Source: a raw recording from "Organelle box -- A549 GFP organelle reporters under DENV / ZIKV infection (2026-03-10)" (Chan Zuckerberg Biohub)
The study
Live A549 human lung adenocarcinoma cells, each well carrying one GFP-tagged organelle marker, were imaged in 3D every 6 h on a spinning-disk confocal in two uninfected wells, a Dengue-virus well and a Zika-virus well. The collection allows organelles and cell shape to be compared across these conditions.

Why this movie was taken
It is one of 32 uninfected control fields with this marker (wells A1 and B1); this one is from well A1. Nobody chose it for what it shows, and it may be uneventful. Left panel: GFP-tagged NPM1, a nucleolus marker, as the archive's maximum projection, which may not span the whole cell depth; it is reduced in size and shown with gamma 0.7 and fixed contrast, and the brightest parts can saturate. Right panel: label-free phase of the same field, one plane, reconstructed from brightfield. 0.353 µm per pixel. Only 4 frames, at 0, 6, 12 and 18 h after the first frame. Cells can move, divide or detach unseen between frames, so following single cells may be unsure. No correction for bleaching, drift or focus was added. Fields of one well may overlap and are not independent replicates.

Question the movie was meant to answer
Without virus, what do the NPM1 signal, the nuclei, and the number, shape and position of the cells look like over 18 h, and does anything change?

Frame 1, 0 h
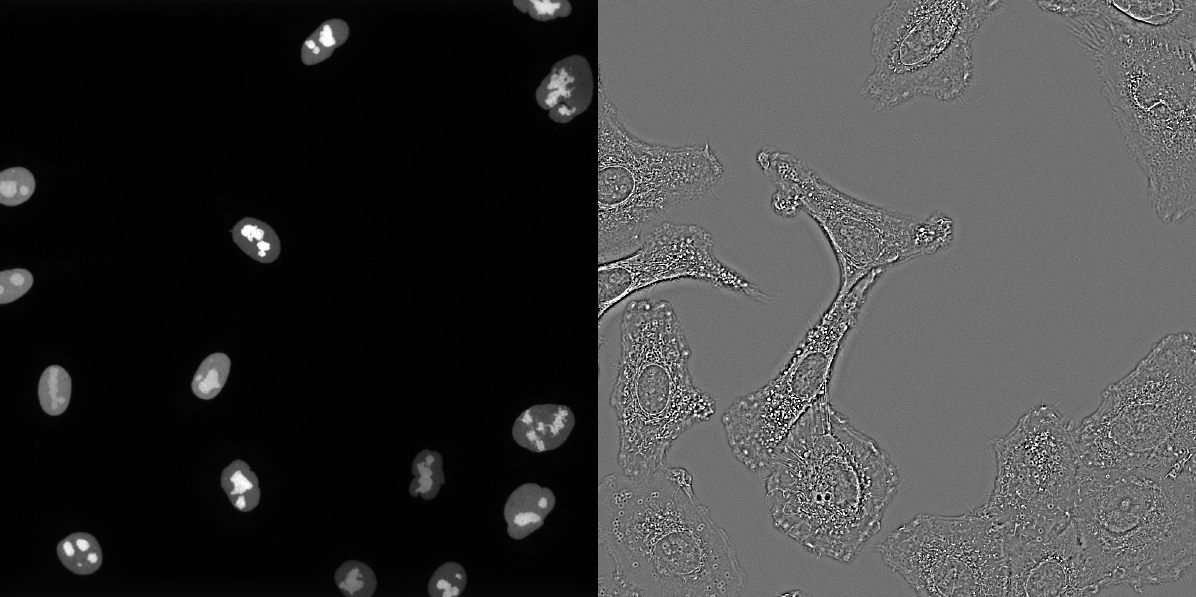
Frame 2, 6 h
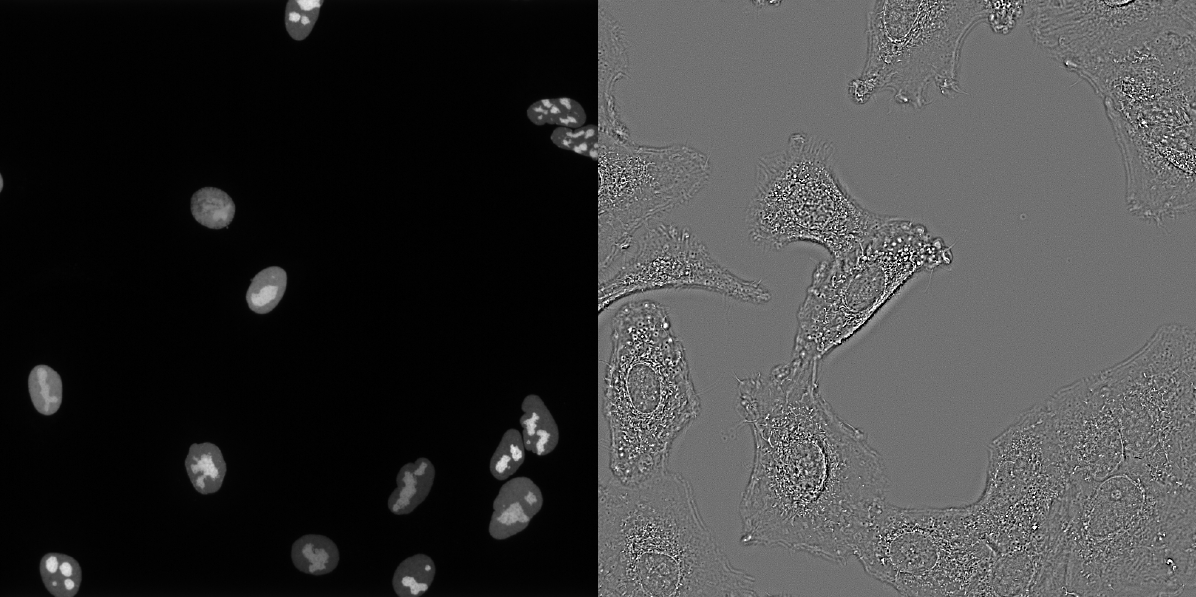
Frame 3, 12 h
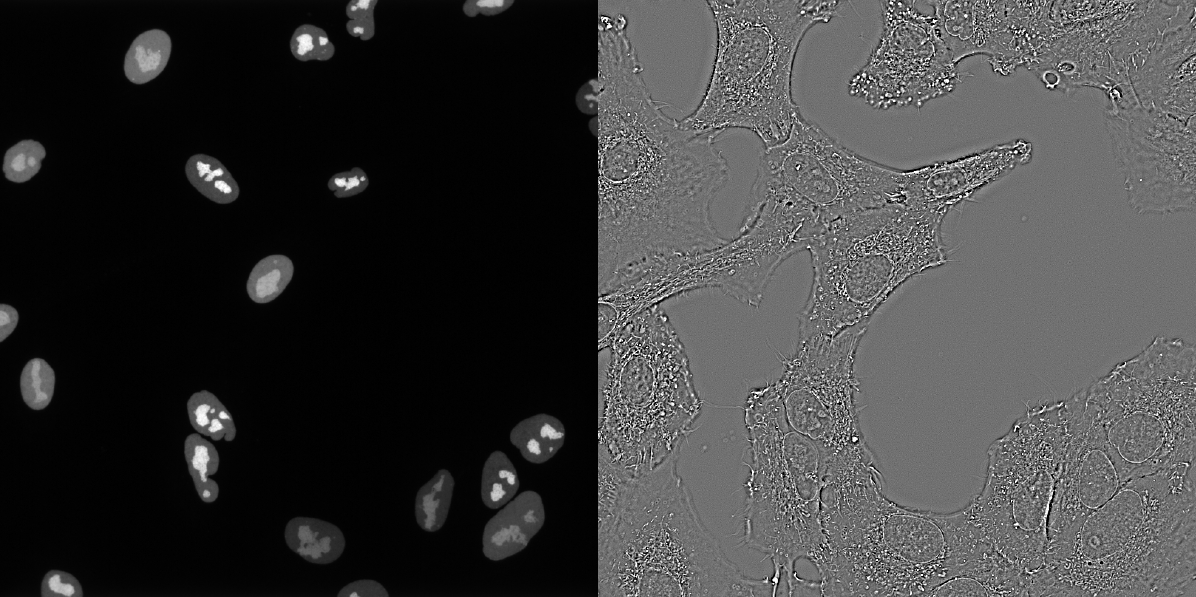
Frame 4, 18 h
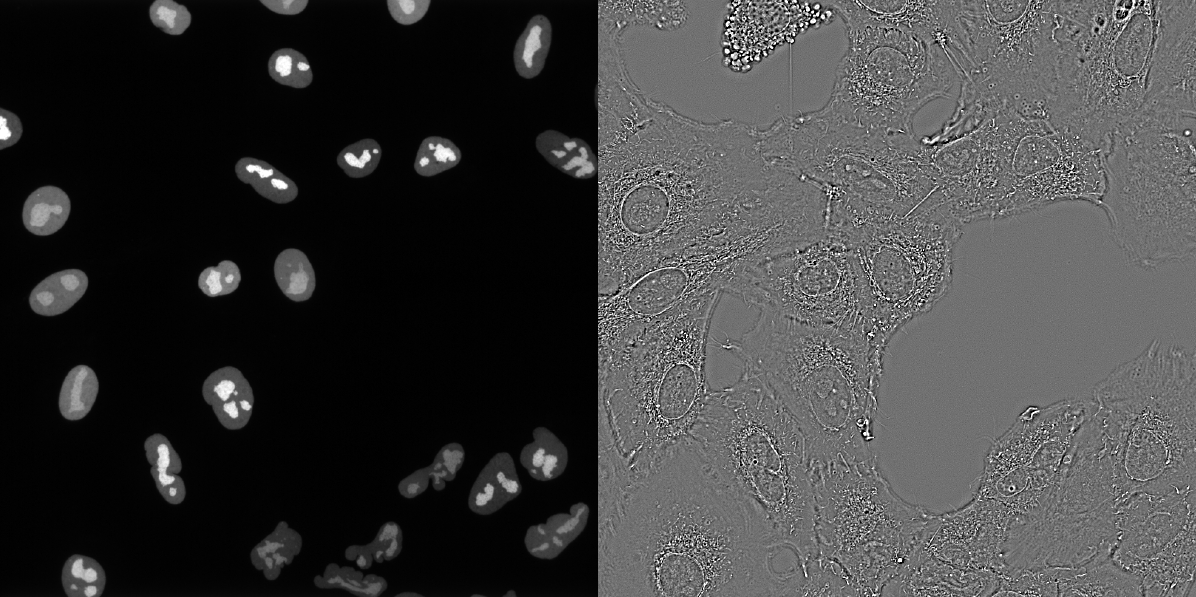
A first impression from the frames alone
Several weak-NPM1 nuclei become jagged or multi-lobed together between 12 and 18 h, without virus. At 18 h several neighbouring nuclei are deeply notched, drawn out or nearly split into joined lobes, whereas similar weak nuclei here were mostly smooth or gently elongated at 12 h. NPM1-rich bodies remain inside the lobes and the cells are flat, so ongoing mitosis or apoptosis fits poorly. The local, late appearance suggests a shared cause: a fragile clone, failed segregation, crowding or cumulative light damage. It matters because nuclear distortion in virus wells could be credited to infection. Notes record one lobed nucleus here at 0 h and lobing in other uninfected fields, so it is not purely a late effect.

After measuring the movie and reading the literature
Uninfected lung cancer nuclei can become deeply lobed
In one uninfected field, five of seven weakly labelled cancer-cell nuclei were notched or lobed at 18 h, against none of six at 12 h, but lobed nuclei also occur in the other three uninfected fields examined and the cause was not directly seen.

The decisive tests of cause (imaging every 10 min through 12-18 h, a chromatin label, lamin staining, the 3D stack) could not be run, so the cause below is inferred.

The shape change is real. At 18 h, 5 of 7 weakly labelled nuclei in this field score as lobed, against 0 of 6 at 12 h. Two are deep, three mild; a further deep one touches the edge. The deep shapes survive a twofold change of threshold and recur in an overlapping field. One-plane phase shows the same lobed outline in single cells for the three nuclei checked best, so stacking in the maximum projection is unlikely there; two others are less clear.

"Together, late, shared cause" is weaker. The only nucleus followed through all frames was lobed at 0 and 6 h, smooth at 12 h and dumbbell-shaped at 18 h. Its area and signal did not change over the last interval, which argues for reshaping without division. Two neighbours fit daughters of one large smooth nucleus at 12 h, but other pairings are possible and no mitosis was seen there. Strong nuclei are lobed too, one each at 12 and 18 h.

Division can be followed by lobes, but not always: 2 of the 4 control events that I could follow by position were, and 2 were not. Published live imaging places bleb formation mostly within 12 h of mitosis, and wrinkles are described as post-mitotic and smoothed by spreading.

Weak NPM1 is not a general marker of lobing: in well B1 at 18 h, 0 of 11 weak and 9 of 30 strong nuclei are lobed. The brightest nuclei are smoothest (1 of 29 lobed), against damage mediated by GFP, but light damage in the twice-imaged overlap (5/12 v 1/6) is not excluded. Closer neighbours go with more lobing, so crowding may contribute. Across controls the count goes from 20/120 to 17/65 at 18 h (p=0.13).

The caution about virus wells stands in part: 14-26% of uninfected nuclei score as lobed per time point in the four control fields. The two virus fields score higher at 18 h (17/36 v 17/65, p=0.047), but one field per virus cannot settle that.

Lobulated A549 nuclei are already reported (PMC11647624); what remains is one nucleus followed in an untreated well. The record reports no nuclear shape, and no paper was found. I judge this ordinary nuclear variability, at about 0.65.

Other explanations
1. Fragile weak clone: fits locality and similar intensity, as sisters alone would. Against a general weak-NPM1 effect: B1 all times weak 4/23, strong 16/90; 18 h weak 0/11, strong 9/30; A1_7 outside the overlap weak 0/5, strong 8/17. For an intensity link: pooled controls rho(level, solidity)=0.31 and B1 0.34; A1_7 outside the overlap -0.26, not significant. Inherited fragility 0.1.
2. Failed segregation: #19 has a narrow neck and #22/#23/#25 could be products of one abnormal division; no chromatin marker. 0.12.
3. Light damage: fields A1_6 and A1_7 overlap, so this area may be exposed twice. Lobed at 18 h 5/12 in the overlap v 1/6 outside (by subtraction): direction fits, numbers too small. Brightest nuclei are smooth (1/29 lobed at level >=100), against GFP-mediated damage only. A rise across controls, 20/120 to 17/65, has p=0.13: neither shown nor excluded. An unexposed well was not available. 0.1.
4. Crowding: closer neighbours go with lower solidity in controls (nearest distance rho=0.29; count within 140 px rho=-0.16). This favours crowding, but sister pairs are close and split masks add bias. Contributing 0.3; sole cause 0.1.
5. Superposition or segmentation: unlikely for #19, #22, #23; weaker exclusion for #25 and #21. 0.03.
6. Ongoing apoptosis: cells flat and nucleoli intact. 0.03.

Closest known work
Nearest: PMC11647624 (opened at passages): scores crumpled or lobulated nuclei in A549, increased by TGF-beta for 48 h and largely prevented by vimentin loss. Same line and phenotype; differs in fixed stained cells, TGF-beta, no tracking. Left as new: only that one untreated A549 nucleus was followed lobed, smooth and lobed again, a case of known reversible nuclear shape.
PMC13761373 (opened at passages): live nuclear blebs typically form within 12 h after mitosis and about half are reabsorbed before the next one. Similar timing and reversibility; differs in MEF/HT1080 and small blebs rather than whole-nucleus lobes.
PMC12910434 (opened at passages): states that nuclear wrinkles develop after mitosis and smooth as cells spread and flatten. Similar principle; HUVEC under shear.
PMC10308086 (opened at passages): model of shape from excess lamina area; says nuclei are rounded right after mitosis and then deform cumulatively. Theory, not A549.
PMC13672370 (abstract only): mitotic slippage gives soft nuclei deformed by microtubules; relevant to a polyploid rival, not tested here.
PMC13650492 (abstract only): nuclear wrinkles rise with density in MCF10A; relevant to crowding.
PMC7072206 (abstract only): excess TPX2 interferes with nuclei reformation in RPE-1; a lead only.

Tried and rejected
A single global threshold merged touching nuclei and made false low-solidity objects (e.g. 12 h #12 and #14); replaced by per-object thresholds, a visual check of 115 flagged objects (low solidity or extreme area), two-way splits and exclusion of mitotic cells or debris. Splits and exclusions are hand-chosen and not blind. General weak-NPM1 link at 18 h: not found in B1. Time trend across controls: not established (p=0.13). Virus comparison: DENV_2+ZIKV_6 lobed 5/25, 13/33, 14/37, 17/36 at 0, 6, 12, 18 h v controls 5/31, 5/36, 10/53, 17/65; at 18 h p=0.047, at 12 h p=0.055. This goes against calling virus wells equal to controls, but rests on one field and one well per virus with non-independent nuclei; no infection effect is claimed or excluded. Main-field fluorescence is hardly saturated (0-335 pixels at >=250 per frame), and outlines lie far below saturation.

